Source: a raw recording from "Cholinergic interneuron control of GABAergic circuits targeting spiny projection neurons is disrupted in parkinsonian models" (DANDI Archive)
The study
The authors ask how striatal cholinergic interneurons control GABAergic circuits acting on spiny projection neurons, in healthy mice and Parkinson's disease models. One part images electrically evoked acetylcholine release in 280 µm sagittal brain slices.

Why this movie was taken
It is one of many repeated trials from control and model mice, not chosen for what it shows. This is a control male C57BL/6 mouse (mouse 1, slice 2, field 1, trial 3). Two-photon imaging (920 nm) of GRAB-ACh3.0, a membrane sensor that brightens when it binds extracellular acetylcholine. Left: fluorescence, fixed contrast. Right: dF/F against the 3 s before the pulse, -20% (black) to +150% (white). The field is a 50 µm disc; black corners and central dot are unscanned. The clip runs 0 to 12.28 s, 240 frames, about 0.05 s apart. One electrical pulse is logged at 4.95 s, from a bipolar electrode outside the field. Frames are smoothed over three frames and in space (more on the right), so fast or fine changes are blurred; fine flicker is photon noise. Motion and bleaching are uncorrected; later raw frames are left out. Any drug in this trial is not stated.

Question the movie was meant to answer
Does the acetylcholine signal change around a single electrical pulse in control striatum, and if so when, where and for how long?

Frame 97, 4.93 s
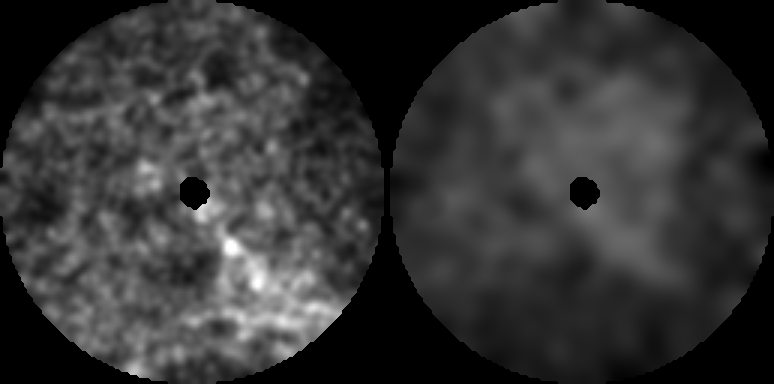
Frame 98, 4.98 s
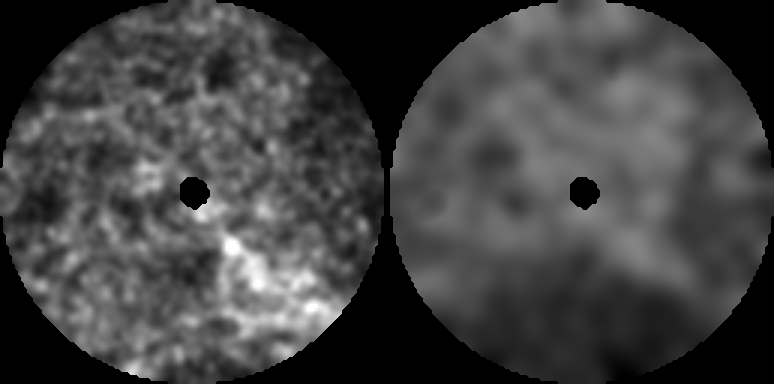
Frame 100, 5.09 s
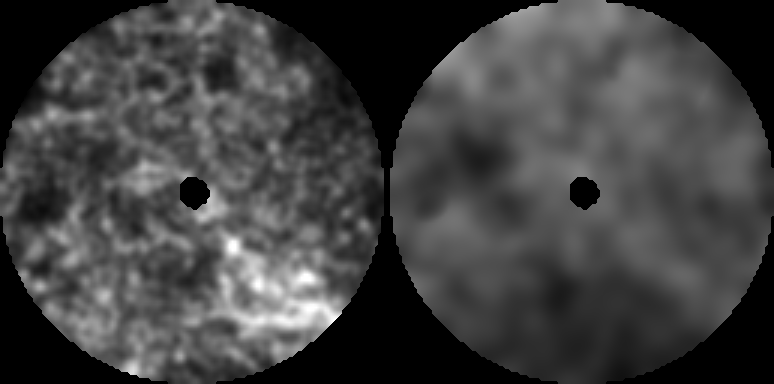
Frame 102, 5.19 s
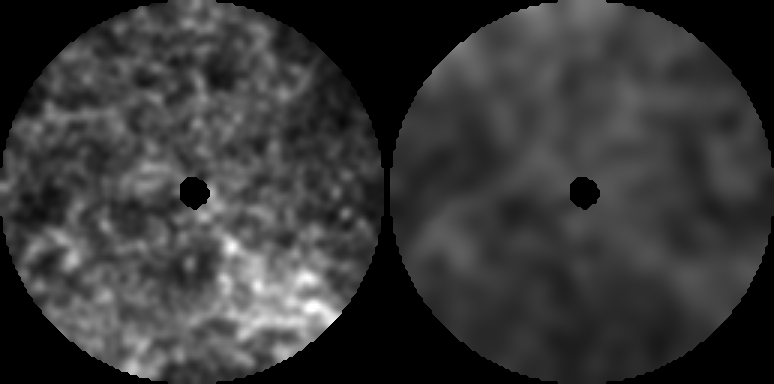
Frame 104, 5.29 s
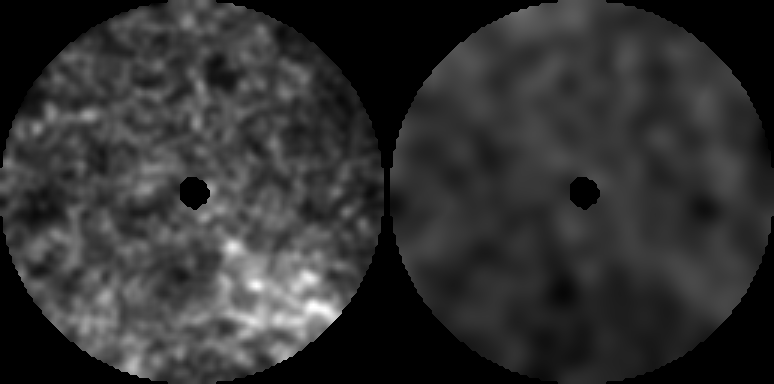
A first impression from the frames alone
A sector nearly a fifth of the disc responds weakly, with a fairly abrupt border, although it carries plenty of sensor. Seen: at 4.98 s this sector is only about 10% above baseline, while the adjoining strand reaches nearly 60% and most other neuropil 40-60%. The contrast is still visible at 5.09 s. The weak sector includes both the brightest membrane and moderate membrane, so resting brightness does not predict the response. Inference: there may be fewer recruited cholinergic axons, a compartment or fibre-bundle border, higher local cholinesterase, or brightness from intracellular or ligand-inaccessible sensor. High resting occupancy by tonic acetylcholine would also shrink dF/F. The notes report the sector, but its cause remains open and a field average would hide it.

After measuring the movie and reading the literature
A bright patch barely responds to acetylcholine release
In the one recording available of one mouse brain-slice field, about a fifth of the imaged area brightened only about a quarter as much as its surroundings after an electrical pulse, although it was brighter at rest; the recording cannot tell whether little acetylcholine reached it or its sensor could not respond.

The tests that would settle the cause cannot be run here: no second trial of this field, no agonist, antagonist or stain. What follows is one sector in one trial.

A single pulse raised the acetylcholine sensor signal across most of the field, but one sector at the rim, a fifth of the disc, hardly took part. It peaks at 11% while tissue at the same distance from the centre reaches 44%. The shortfall, 29 points, is far beyond the 3-point extremes of unstimulated windows. Motion, saturation and duplicated frames do not account for it, the same disc position in 5 of 5 other movies shows no comparable loss, and smoothing or excerpting could not create it. It survives drawing the sector on early frames and measuring on later ones.

The sector is not dim: its resting light is about 1.75 times that of radius-matched tissue. Normal neuropil with unresponsive light added would show a normal absolute rise. Instead, at every matched resting brightness the rise is about a quarter or less of that outside, and 66 of 75 blocks lie below half the expected rise, against 25 of 295 outside. Unresponsive light merely overlying normal neuropil is therefore excluded.

The border is less certain. The response falls from 47% to 10% over about 5 um, but with the sector drawn on independent frames the later response changes gradually over about 8 um. The interior, at 0-5%, fits little release with some spill-in or out-of-focus light, and fits a block of unresponsive sensor equally well.

The first reader said the sector carries plenty of sensor. Brightness shows fluorophore, not sensor that acetylcholine can reach, so that step is unproven. Two of five other movies contain smaller bright, weak patches resembling a cell body and a spindle. None approaches this one in size.

I favour a terminal-poor structure such as an axon fascicle (about 40%), barely ahead of non-responding sensor (about 35%). Strand alignment is mixed evidence: the bright side exceeds its rotated copies, but I chose that side after looking, and the whole sector does not. A release compartment, high occupancy or high cholinesterase are less likely; decay is no faster and undershoot is not clear, both weak tests.

By its text and caption, the source reports trial-averaged traces and box plots, no spatial map. The nearest opened paper describes micrometre-scale restriction of evoked sensor signals; what is left as new is this single bright, weak sector, cause unknown. Practically, a field average mixes the two tissues: in frames 98-101 the whole field reads 30.1%, and 38.3% without the sector.

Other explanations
1. Sensor that cannot respond: intracellular, overexpressed, or in an unhealthy cell or dendrite. About 35%. For: smaller bright-and-weak patches in 2 of 5 other movies look like a soma-like body and a spindle. Against: inert light merely added to normal neuropil is excluded because dF itself is low (0.39 of field median; F0-matched bins). Inert structure would have to replace responsive membrane. One small soma seems too small for a truncated 363 um2 (inference); a large cell or several cells remain possible.
2. True release compartment (striosome or poorly recruited cholinergic axons). About 10%. For: weak dF at ordinary F0. Against: no marker. A border of a few um is steeper than distance from an electrode about 150 um away would give (inference).
3. High resting occupancy or high cholinesterase. About 10%. Undershoot -0.04 +/- 0.25% (whole) and -0.67 +/- 0.36% (deep), decay tau 0.32 +/- 0.04 s against 0.27 +/- 0.01 s: weakly against. The deep value leans towards undershoot, and neither is excluded.
4. Noise, motion, bleaching, scan phase, saturation or processing. Under 5%.

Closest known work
Nearest: PMC13214266 (opened, passages): electrically evoked GRAB signals are spatially restricted, spread constant about 0.7 um for serotonin and a narrow range for others including acetylcholine (by iAChSnFR); dF/F there correlates little with F0, and a puff tested sensor access. Same: local, non-uniform evoked sensor signal. Differs: release sites, not a bright weak sector tens of um wide, and not striatum in the passages read. Left as new: only the single bright, weak sector, cause unknown. PMC12711930 (opened, passages): heterogeneous striatal acetylcholine by two-photon in behaving mice. Same: tissue and transmitter. Differs: about 50 x 50 um tiles, as wide as this field; iAChSnFR; behaviour-evoked. PMC13320840 (opened): source, field averages. PMC5359318 (not opened, abstract): cholinergic control of striosome and matrix firing. Searches for fascicles lacking release returned nothing close.

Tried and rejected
Extra inert fluorescence over normal neuropil: rejected, dF is low at matched F0. Radial scan phase: rejected by radius matching. Fixed position fault: absent in 5 of 5 other movies. Motion, saturation, duplicates: rejected. Circular choice of sector: weak response survives split frames, sharp border does not clearly survive. Three-frame and spatial smoothing: would soften a real border, and cannot lower dF in a block reaching over 8 um inside. Clip excerpt: baseline and response are both in it; trial averaging was not applied. Offset error: would change dF/F but not dF. Fibre-like texture: mixed. Later peak deep in the sector (frame 101 against 99): SNR 6, not relied on.

